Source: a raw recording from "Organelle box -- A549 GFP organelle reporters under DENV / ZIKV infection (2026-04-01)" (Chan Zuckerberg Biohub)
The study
Live human lung adenocarcinoma A549 cells, each well carrying one GFP-tagged organelle marker (SEC61B, TOMM20, EEA1 or CLTA), were left uninfected or given Dengue or Zika virus, and imaged in 3D every 6 h on a spinning-disk confocal.

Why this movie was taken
It is one of 18 Dengue fields with the SEC61B marker (wells A3 and A4; this is A4), collected for comparison with Zika and uninfected wells. Nobody chose it for what it shows. Left: GFP-SEC61B, marking endoplasmic reticulum, as a maximum projection that may miss part of the cells' depth; gamma 0.7, fixed contrast, the brightest parts may saturate. Right: one plane of label-free phase, reconstructed from brightfield, same field. 0.352 µm per pixel. Four frames, at 0, 6, 12 and 18 h after the first; filming began a few hours after virus was added, exact delay and dose not given. No channel shows which cells are infected, and no nuclear or membrane channel is shown. Cells can move, divide or detach unseen between frames. Bleaching, drift and focus are uncorrected. Fields of one well may overlap and are not independent replicates.

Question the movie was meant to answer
Do the distribution and brightness of the ER marker, and the cells' shape and number, change over 18 h in a Dengue-exposed well, and does any change differ from uninfected wells?

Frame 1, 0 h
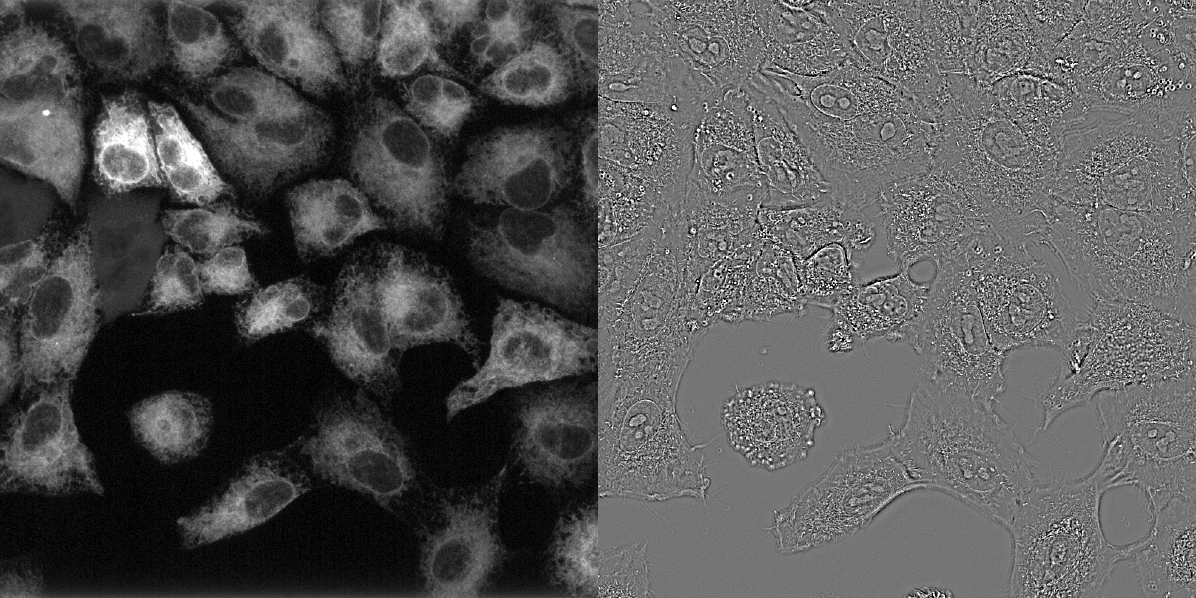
These A549 cells carry GFP on SEC61B, a subunit of the Sec61 translocon, the channel through which ribosomes feed new secretory and membrane proteins into the endoplasmic reticulum. The ER is continuous with the nuclear envelope, so the marker outlines nuclei and a network that is dense around them and loosens toward the cell edge.

Dengue depends on this organelle. From other work, its polyprotein is inserted through the translocon, and viral proteins then fold ER membrane into replication vesicles, too small to resolve here, and larger perinuclear membrane clusters that might be visible. The experiment asks whether the ER redistributes, changes in brightness, or is lost along with the cells.

For now the ER looks largely intact: most cells show nuclear rims and a lacy periphery, and they spread in a patchy sheet with open gaps. Marker level already varies widely. Two adjacent cells are far brighter, probably from higher expression, perhaps as sisters, while a cell just below them has only faint, even signal without a network, probably expressing little or no tagged protein. Several small cells beside the gap have lobed or multiple nuclei, and one isolated cell is compact and granular in phase; it could be dividing, poorly attached or stressed. Infection cannot be assigned to any of them, so this is an early reference rather than an uninfected baseline.

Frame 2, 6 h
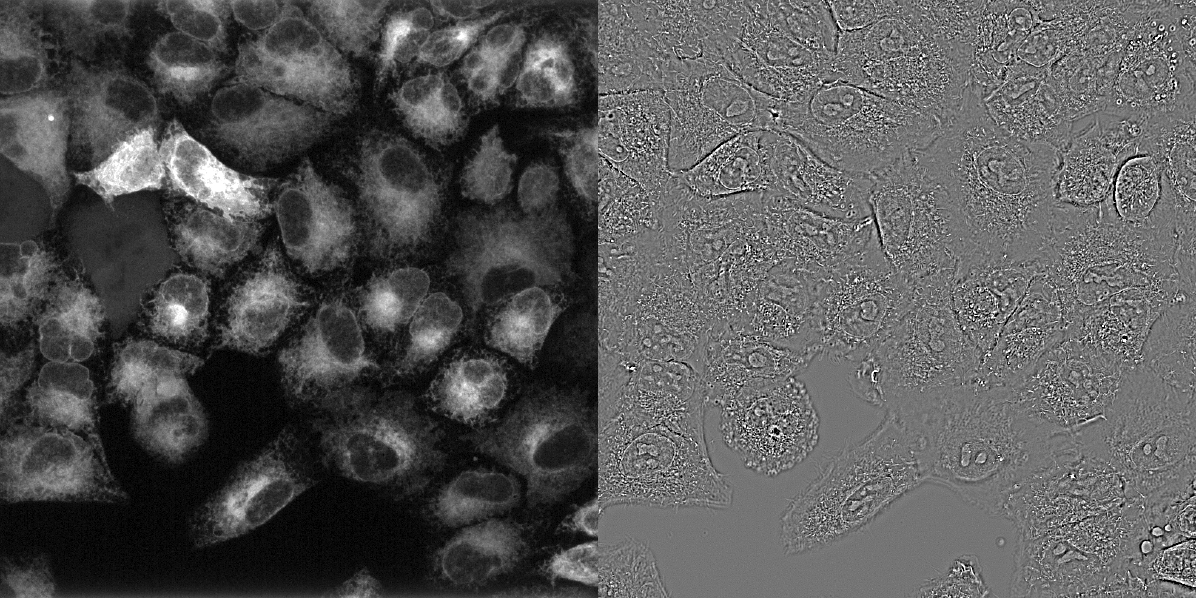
Several cells have gathered ER into a compact patch beside the nucleus. The clearest is a small cell next to the faint one, where SEC61B is concentrated against one side of the nucleus while a lacy network persists around it; others lie at the right of the gap and in the upper sheet. About a dozen such patches stand out where none did at 0 h. Flaviviruses are known to converge ER clusters beside the nucleus (PMC10754076), so early Dengue remodelling is a plausible reading. ER crowded around the centrosome or a thicker cell in projection could look similar, but three uninfected fields at this hour hold none as compact, while a field of the other Dengue well has several.

The population is not collapsing: cells have moved and spread into the gap, and more small cells now crowd its margin, probably from migration and unseen divisions. Uninfected cells fill their gaps too. In the upper right sheet one cell is drawn up and refractile in phase against a compact neighbour, perhaps a pair respreading after division. The two bright cells and the faint one keep their ranking, supporting stable differences in expression. The compact granular cell is still disc-shaped with a blebbed margin, now touching a neighbour, which makes ordinary mitosis an unlikely explanation; poor attachment or stress remain possible.

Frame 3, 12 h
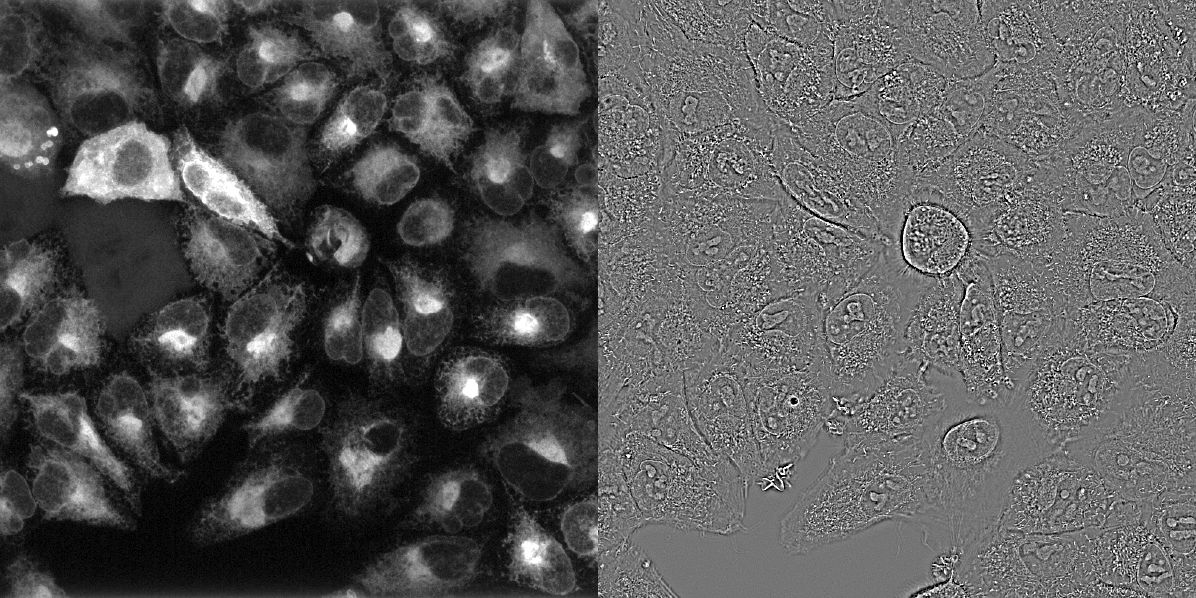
SEC61B-bearing ER has condensed beside the nucleus in many more cells, with nearly three times as many compact patches as at 6 h. The small cell next to the faint one now has a broader, sharper-edged mass pressed against its nucleus, and its neighbour, diffuse at 6 h, has gained one. Lacy peripheral ER and nuclear rims persist in most of these cells, and mean signal over the cell-covered area is unchanged, so they are probably concentrating existing ER rather than fragmenting or greatly expanding it. Uninfected fields at this hour, with similarly crowded cells in one of them, have almost no such masses, whereas a field of the other Dengue well has as many. That ties the response to Dengue exposure rather than to crowding or time in culture. Dengue builds convoluted membranes and vesicle packets (PMC8540793), which could make up such masses, though nothing here labels viral proteins.

The brightest pair, partly saturated, and the faint cell show no comparable compact mass. The single-nucleus bright cell has nevertheless changed: its reticular texture at 6 h has become a more even signal. At the left edge one cell holds an arc of bright SEC61B globules as well as a rounded central mass.

Cell loss is still limited. One cell has rounded up, with ER packed to one side around dark spaces and retraction fibres still attached; mitosis or stress-driven detachment would both fit. The compact granular cell is no longer disc-shaped: a flat cell about 12 µm away carries the same kind of dark inclusion and a perinuclear mass, so it is probably the same one after spreading, which argues against irreversible decline.

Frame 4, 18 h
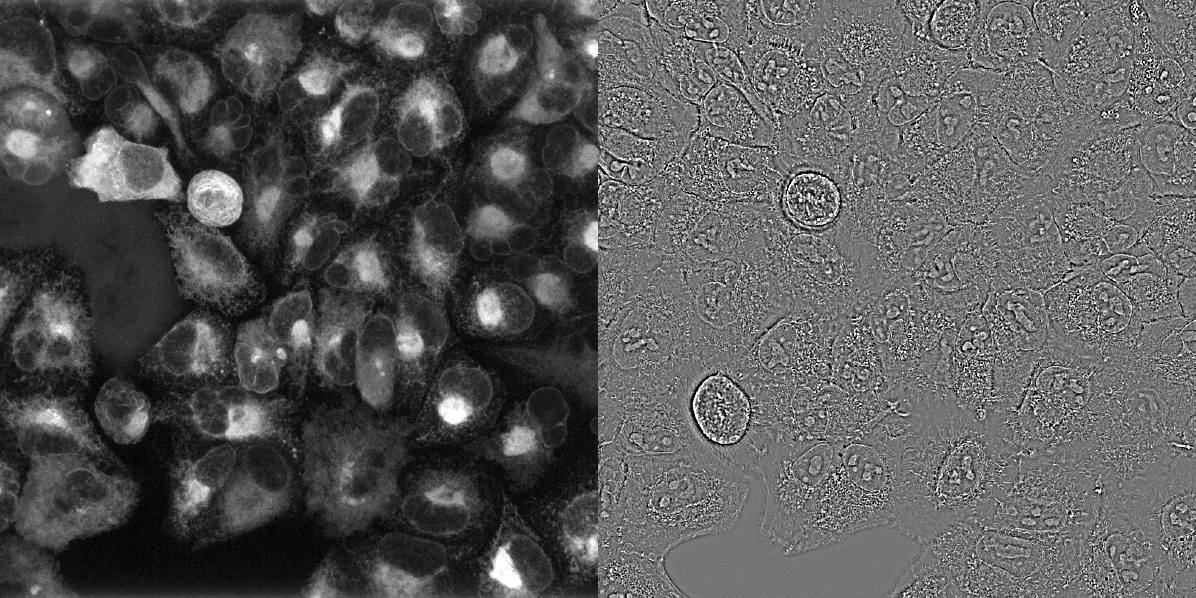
The perinuclear ER masses persist, and in several cells they have grown, but a count of compact patches is no higher than at 12 h, so the response has stopped spreading through this field. In the isolated cell to the right of the close-up region, the mass is rounder and its brightest part has widened from about 57 to 87 µm², while the surrounding network, lacy at 12 h, is sparser and punctate. This cell is probably moving ER from periphery to centre, as expected if flavivirus proteins are converging ER clusters (PMC10754076). Bleaching is a weak alternative, because uninfected cells imaged the same way hold their mean signal. Uninfected fields still have at most one comparable mass at this hour, and a field of the other Dengue well has dozens, so Dengue exposure is the likely cause, although no cell's infection is marked.

The response is uneven: a cell beside the faint one keeps an open network, several flat cells show even, networkless signal, and an elongated cell, probably one with a sharp mass at 12 h, now has diffuse signal with only specks left.

The binucleate bright cell has probably rounded up: a bright sphere lies near its place, its ER in layers around a dim centre, which suits mitosis. A second rounded cell keeps a one-sided ER mass, but its remaining ER also lies in layers around a dark centre and phase shows no clear nucleus with nucleoli, so it may be dividing with its mass intact; detachment under stress is not excluded. The 12 h rounded cell is untraceable. Cells still spread into the gap, so broad cytopathic loss is not visible.

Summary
A549 cells thread new membrane and secretory proteins through the Sec61 translocon into an ER continuous with the nuclear envelope. From other work, Dengue makes its polyprotein at the ER (PMC6756788) and folds the membrane into replication sites (PMC8540793). At 0 h most cells kept a lacy, spread ER with clear nuclear rims. By 6 h several had gathered SEC61B beside the nucleus, and by 12 h many held a compact, sharp-edged mass there. By 18 h the masses persisted and some were larger, but they were no more numerous; in at least one cell the peripheral network had thinned. Most nuclear rims survived, so the cells seem to have concentrated part of the ER rather than fragmented it. The response was uneven: the brightest pair and the faint cell showed no comparable mass, several flat cells ended with even, networkless signal, and one elongated cell probably lost its mass between 12 and 18 h. Meanwhile cells filled much of the gap, and only a few rounded up, some of them probably to divide.

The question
Largely answered for ER distribution. Compact perinuclear patches number about 0, 12, 33 and 33 at 0, 6, 12 and 18 h. Three uninfected fields from two wells, counted the same way, never exceed one, even where cells are as crowded, while a field of the other Dengue well gives 0, 7, 32 and 39. A Zika field gives only 0, 5, 6 and 7. The change therefore differs from uninfected wells and repeats in a second Dengue well, though fields are few and infected cells are unmarked.

Brightness rises inside the masses, but mean SEC61B over cell-covered area stays nearly flat here and in uninfected fields. This points to redistribution with little bleaching; saturation and projection still prevent a true total. Cell spreading and number do not clearly differ: here the covered area rises from about 88% to 97%, and uninfected fields close their gaps as well. Rounding is rare, and no broad cell loss is visible by 18 h.

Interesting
First, many cells at 12 and 18 h hold one mass in a nuclear indentation or beside nuclear lobes. The ER may be gathering at the centrosome and deforming the nucleus. But uninfected cells also have lobed nuclei, with ordinary ER beside them, so lobing alone is no sign of infection. Other work disagrees on mechanism: Zika compartments associate with the centrosome and need microtubules for their organization (PMC8699624), and one-sided Zika and West Nile clustering in A549 cells depends on HDAC6 and microtubules, as in aggresomes (PMC13288479), whereas another study found Zika ER clusters moving to the nucleus without microtubules (PMC10754076). Staining for centrosomes, vimentin and viral NS3 or double-stranded RNA, plus HDAC6 or dynein inhibition, would test this for Dengue.

Second, a cell at the left edge, with one bright SEC61B spot at 0 and 6 h, shows an arc of bright globules at 12 h beside a rounded central mass that is already there. At 18 h a cell in about the same place has a mass, and the arc is gone. The globules might be ER whorls, aggregates or ER being degraded; nothing shows them merging into the mass. Similar globules appear in a few cells of the Zika field. My confidence is low; faster imaging, electron microscopy and LC3 or lysosome markers could separate these.

Third, the brightest cells here lack masses, but high expression is not protective: in the other Dengue well, a bright group without masses at 12 h, probably in division, shows them in its four bright cells at 18 h. The pair here may be uninfected, delayed, or hide a mass by saturation. Lower-exposure imaging and viral antigen staining, scored against marker level, would tell.

